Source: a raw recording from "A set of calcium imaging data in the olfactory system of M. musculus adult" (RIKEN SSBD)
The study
In vivo two-photon GCaMP imaging of the adult mouse olfactory system, from sensory neurons to mitral/tufted cells, comparing activity during nasal airflow and during odors at several dilutions.

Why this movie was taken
It is one trial of many, not chosen for what it shows; the same series includes trials with increased nasal airflow. This one is labelled amyl acetate 1:2000 (inferred from 'aa2000'). The field is olfactory bulb glomeruli, with signal inferred to be from mitral/tufted cell dendrites; the GCaMP variant is not recorded. Artificial sniffing, one cycle per 0.6 s, is inferred. Both panels show the same 505 x 24 µm strip (0.66 µm per pixel, enlarged 3x). Top: fluorescence in gray, fixed contrast. Bottom: dF/F against the mean of 36-41 s, with 4 µm blur: black no change, red +30%, yellow +80%, white +150% or more, blue -25%, cyan -50%. There are 253 frames, 0.111 s apart, each the mean of 3 scans, covering 36.0-63.9 s of a 70 s recording. Stimulus times are not recorded; onset at about 43 s is inferred from sampled trials of the series, and offset is unknown. Motion and bleaching are uncorrected, and detector offset is not subtracted.

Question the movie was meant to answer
Does fluorescence along the strip change around the odor period, and if so where, when and in which direction?

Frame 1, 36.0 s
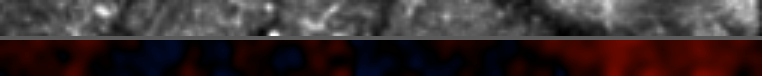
The strip crosses the glomerular layer of the mouse olfactory bulb, where sensory axons carrying the same odorant receptor converge and excite the apical tufts of mitral and tufted cells. GCaMP, inferred to be in those tufts, brightens when calcium enters through glutamate receptors and voltage-gated channels. Periglomerular and short-axon cells inhibit sensory terminals and tufts, so an odor can raise some glomeruli and silence others. From other work, many sensory neurons also respond to the mechanical push of airflow, so inhalation alone can drive a glomerulus rhythmically. The trial asks how amyl acetate at 1:2000 changes activity already paced by artificial sniffing.

At this moment, well before the inferred odor onset, the network is at baseline but not silent. The textured, tuft-like neuropil is interrupted by dark gaps, probably vessels or borders between glomeruli. Tufts beyond the most prominent gap, toward one end of the strip, sit about 9% above their own pre-odor mean (5–13% locally, understated because detector offset is not subtracted). Tufts at the opposite end are about 4% up, and the groups between lie near their means. That excess probably reflects airflow-driven or spontaneously active glomeruli caught near a peak, though one frame cannot exclude tissue motion or a slow decline across the baseline window.

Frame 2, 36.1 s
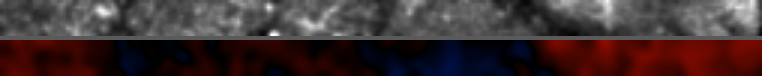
Still in the pre-odor baseline, the tufts beyond the prominent gap stay elevated, and their excess now reaches more evenly to the end of the strip, at about 12% above their mean. The opposite end rises too, from about 4% to 7–8%. The tufts just across the gap sit about 2% below theirs, so the sign changes at an anatomical border, as expected if neighbouring glomeruli receive different receptor inputs and peak at different times.

A 0.11 s step is about a fifth of the inferred sniff cycle, so the extra rise could be calcium still entering after an inhalation. Slow bleaching would not raise the signal this fast, and the tissue shows no measurable sideways shift, though a change of focal depth is not excluded. One step is close to flicker; a return about 0.6 s later would favour airflow.

The elevated stretch spans about 145 µm, wide for a mouse glomerulus, whose median effective diameter is about 78 µm (PMC12686850), so it may be two.

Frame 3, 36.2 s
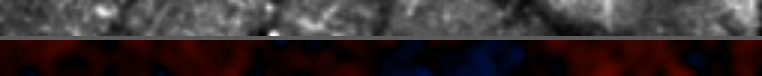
Calcium in the tufts beyond the prominent gap begins to fall: they lose more than half of their excess in this single step, from about 12% to 4–5% above their mean. The part nearer the gap keeps about 6%, while a patch closer to the far end drops from about 14% above its mean to it. The opposite end falls at the same time, from about 7–8% to 3–4%, as if a shared inhalation-driven calcium rise were now clearing.

The fall is quick for the slower GCaMP variants but possible for a fast one, and the variant is not recorded. The tissue does not slide measurably, although a small focal shift or noise could add to the uneven loss in the far patch.

The tufts just across the gap remain slightly below their mean. Two distant groups falling together fits a common drive such as airflow, but only repetition near 0.6 s would support it.

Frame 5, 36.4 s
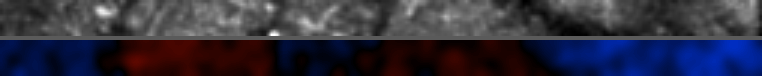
The tufts beyond the prominent gap pass from above to below their mean while a neighbouring group rises, as expected if airflow excites glomeruli at different phases. The far group falls from about 4–5% above its mean to 12% below over two successive steps; the tufts at the opposite end follow, to about 6% below. The tufts just across the prominent gap climb from about 2% below to 3% above their mean, opposite in sign to the far group. A stretch of about 100 µm between two dark gaps rises slightly, to about 6%, a small change that may not belong to the same rhythm.

Because the baseline averages whole sniff cycles, a dip below it probably marks a trough after calcium clearance, not necessarily inhibition. Peak to trough takes about 0.3 s, half the inferred cycle.

Opposite changes meet near anatomical gaps and the fine landmarks stay in place, which favours glomerular activity over movement, though a tilted focal shift remains possible. The rhythm still needs a repeat.

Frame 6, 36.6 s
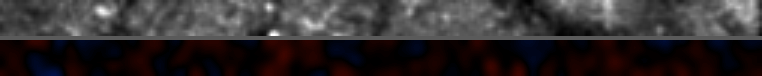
Glomerular groups that had diverged now lie close to their own means together, still in the pre-odor baseline, because some are rising as others fall. The far group recovers from about 12% below its mean to 1–2% above in one step, and the opposite end returns from 6% below with it. A new inhalation driving sensory axons, and so calcium entry into the tufts, could do this in 0.11 s. The tufts just across the prominent gap give up most of their small excess, and the 100 µm stretch falls from about 6% to near its mean.

The tissue has not moved sideways, and the small patches left near zero are no larger than noise, so they do not need a movement to explain them; a focal shift is still possible.

At about 0.55 s after the first frame, just short of one inferred sniff, the far group is climbing but has not regained its initial excess. Its recovery runs in the right direction for an airflow rhythm, but does not yet confirm one.

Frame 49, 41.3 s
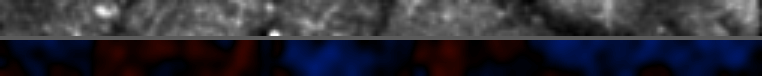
Still before the inferred odor onset, the glomeruli cycle around their baselines with a steady 0.60 s period and settle at no new level, which makes airflow pacing the better explanation. The tufts beyond the prominent gap swing by about 11–12% either side of their mean, and the opposite end follows by about 7%, in step to within roughly 10 ms. In the latest cycle the far group climbed to about 10% above its mean, fell to 12% below within 0.3 s, and is now starting to recover. The tufts just across the prominent gap cycle weakly, by about 3%, nearly in antiphase: either their input arrives late, or inhalation mainly inhibits them, as clean air does to some mitral and tufted cells (PMC6597857).

The 100 µm stretch between two dark gaps wanders slowly by a few per cent and carries hardly any sniff rhythm, so this airflow does little for it. Phase reverses sharply at glomerular borders and no sniff-locked sideways shift appears, so breathing-locked motion is at most a minor contributor. Low tufts are probably in a trough, not odor-inhibited; an odor effect must alter this rhythm or its average level.

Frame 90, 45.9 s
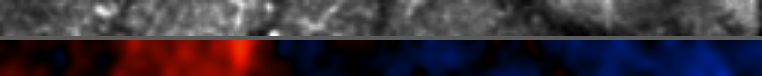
Odor input has swept into two neighbouring glomerular groups and briefly overwhelmed their sniff rhythm. From about 43.75 s, some 0.7 s after inferred onset, tufts in the 100 µm stretch and at the opposite end brighten together, peaking near 44.1 s at about 85% and 70% above their means, with parts beyond 120%. The next inhalation adds no separate peak. The opposite end falls to half its peak by about 44.4 s and is cycling near baseline by 45.5 s. The 100 µm glomerulus decays more slowly and still holds about 15–20%, with a small sniff ripple. Fast adaptation, in sensory neurons or through bulbar inhibition, probably ends the burst. A thin process near one border outlasts its surroundings, at about 30–35%, probably a strongly driven dendrite.

Within the same sniff, the tufts beyond the prominent gap lose their above-baseline peaks. They still swing with each inhalation, but between about 0 and 20% below their mean. The two groups between dip by up to 10% and 6%. Recruited inhibition, or less receptor input, could lower them; bleaching would not start so abruptly or spare their neighbours.

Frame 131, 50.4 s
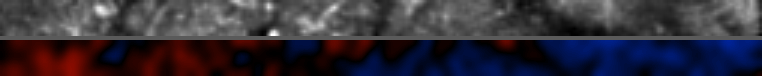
The odor response settles into a weaker, sniff-paced form. The 100 µm glomerulus loses most of its sustained excess and now follows the sniff, an entrainment it scarcely showed before odor: it rises to about 8–12% and sinks almost to its mean between inhalations, peaking some 50 ms after the opposite end. Each breath probably carries a fresh pulse of odor to its receptors, with the first, large response adapted. The thin process at the border has returned near its mean since about 47–48 s.

The opposite end behaves differently after its own burst: its inhalation peaks grow from about 10% to 12–17%, well above the 5–9% before odor, so its sniff-driven input has facilitated. Both adapting and facilitating drive over repeated inhalations are known at mitral and tufted cell dendrites (PMC8059884).

The tufts beyond the prominent gap have not recovered: they peak at or just below their mean and fall about 20% below it. Their swing is only slightly smaller, so mostly their average level has dropped. Lasting inhibition or weaker tonic receptor input would fit. Uniform bleaching would not, because the opposite end strengthens meanwhile.

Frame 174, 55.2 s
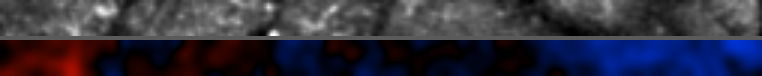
The glomeruli hold an adapted plateau, with the odor response reduced but still present. The 100 µm glomerulus keeps its sniff-locked cycle undiminished: its tufts rise about 7–12% above their mean after inhalation and fall to it or slightly below at the trough, averaging about 4% up. Calcium clears between sniffs, yet a rhythm so strong, absent before odor, implies that odor pulses still reach it. The opposite end peaks steadily near 14–16%, about twice its pre-odor height.

The tufts beyond the prominent gap remain depressed: they reach about their mean only briefly, then sink to nearly 20% below within 0.3 s and begin recovering. The groups between stay near baseline, apart from one process that brightened for about half a second near 51 s, so uniform bleaching cannot explain the loss.

The far group's depression has barely changed while the neighbouring glomerulus's excitation fell from about 85% to a few per cent. Inhibition driven in proportion to that excitation looks unlikely. Inhibition from glomeruli outside the strip, weakened sensory input or a local focal drift would fit.

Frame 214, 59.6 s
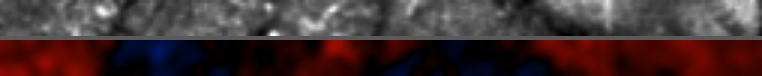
At about 55.7 s the odor effects reverse together, within roughly one sniff, as expected if odor delivery stopped. The tufts beyond the prominent gap jump from 15% below their mean to 15% above by 55.9 s and then overshoot: their peaks reach about 13–17% for several sniffs, against 9–12% before odor, while their troughs are back near 10% below. They were probably held down and then released, by withdrawal of inhibition or return of receptor input.

The excited groups do the opposite. The opposite end skips its inhalation peak near 55.9 s, sinks to about 13% below its mean, and needs some 2 s to rebuild peaks near 10%. The 100 µm glomerulus loses its sniff rhythm, dips about 8–9% below its mean, and recovers over about 3 s. Adapted sensory neurons with little drive left, or lingering inhibition, would do this. The two groups between rise, with peaks to about 10%.

Opposite, glomerulus-specific rebounds in one sniff rule out bleaching or slow focal drift as the main cause. The effects have lasted about 12 s, from 43.75 s, so that is probably how long the stimulus ran. The tufts just across the prominent gap again peak in the far group's trough.

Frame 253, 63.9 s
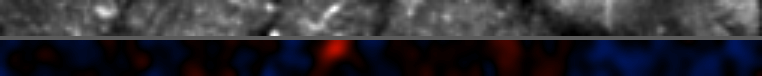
The glomeruli have held their recovered, airflow-like rhythm to the end of the movie, and the far group's rebound has faded. The tufts beyond the prominent gap swing again between about 13% below and 9–12% above their mean, as before odor, and the opposite end follows in step, averaging about 4% up with peaks of 8–15%. The tufts just across the prominent gap do the reverse, rising about 6–9% while both ends are low, through later-arriving input or inhibition timed to inhalation. The 100 µm glomerulus lies near its mean and has lost nearly all sniff locking, so the rhythm it carried earlier was odor-borne. Its return to baseline weakens bleaching as an account of its dip.

A bright process in the neighbouring glomerulus is about 15–20% up through nearly every sniff phase from about 63.0 s. It had similar brief bouts near 39.7, 51.1 and 59.5 s, so lasting dendritic calcium, independent of the sniff, is likely, though a slight displacement could contribute.

Overall, the odor period brought a strong, rapidly adapting excitation of two glomerular groups and a prompt, reversible suppression of another, though a single trial cannot prove that amyl acetate caused either.

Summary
In the olfactory bulb, sensory axons sharing an odorant receptor excite the mitral and tufted cell tufts of one glomerulus, while periglomerular and short-axon cells restrain them. Before odor, tufts cycled every 0.60 s, as expected if each artificial inhalation drives calcium entry. The group beyond the prominent gap swung about 12% either side of its mean, the opposite end about 7% in step with it, and the tufts just across the gap about 3% in antiphase. The 100 µm glomerulus between two gaps was barely paced.

From about 43.75 s the 100 µm glomerulus and the opposite end surged to 85% and 70% above their means, peaking near 44.1 s, then decayed within 1–2 s. Both then followed the sniff at a small excess until about 55.5 s. In the same first sniff, the far group lost its above-baseline peaks and ran about 9% below its mean. At about 55.7 s everything reversed: the far group rebounded above its pre-odor peaks, while the two excited groups undershot and recovered over 2–3 s.

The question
Yes: fluorescence changes in both directions, abruptly, from about 43.75 to 55.7 s. It rises strongly and transiently in the 100 µm glomerulus and the opposite end, with a weak sniff-locked remainder. It falls in the far group for the whole 12 s, with troughs near 20% below the mean and peaks near the mean. The two groups between dip slightly. Sharp glomerular borders, stable landmarks and opposite rebounds exclude bleaching and make motion a poor explanation.

A trial of increased airflow over the same strip changes at nearly the same times but differently: the 100 µm glomerulus falls by up to 10%, the group beside it rises about 34%, and the far group's peaks first rise to 18%. The odor trial is therefore not simply more airflow. The opposite end rises in both (40% with airflow), so its later excess is not odor-specific. With one trial each and unrecorded valve times, assignment to amyl acetate is likely, not proven.

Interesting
1. The 100 µm glomerulus is nearly unpaced by air, yet odor makes it burst, adapt and then follow every sniff about 50 ms after the opposite end. The later rhythm is probably pulsed odor input. I am confident of the change, less of the cause; bulbar output can adapt while sensory input stays stable (PMC8474650). Imaging terminals and tufts together would locate the adaptation.

2. The far group's suppression starts with the burst but stays constant as it fades, so it does not scale with it. Lateral inhibition is possible, but suppressed mitral and tufted cell signals elsewhere nearly always accompany reduced glutamate input (PMC8059884), so receptor antagonism or weaker sensory drive deserves equal weight. Moderate confidence; glutamate imaging with and without GABA receptor block would separate these.

3. At the end, excited groups undershoot and the suppressed one overshoots. Adaptation outlasting the odor, and release from suppression, would do this. I am confident of the timing; varying odor duration would test whether the rebounds grow with it.

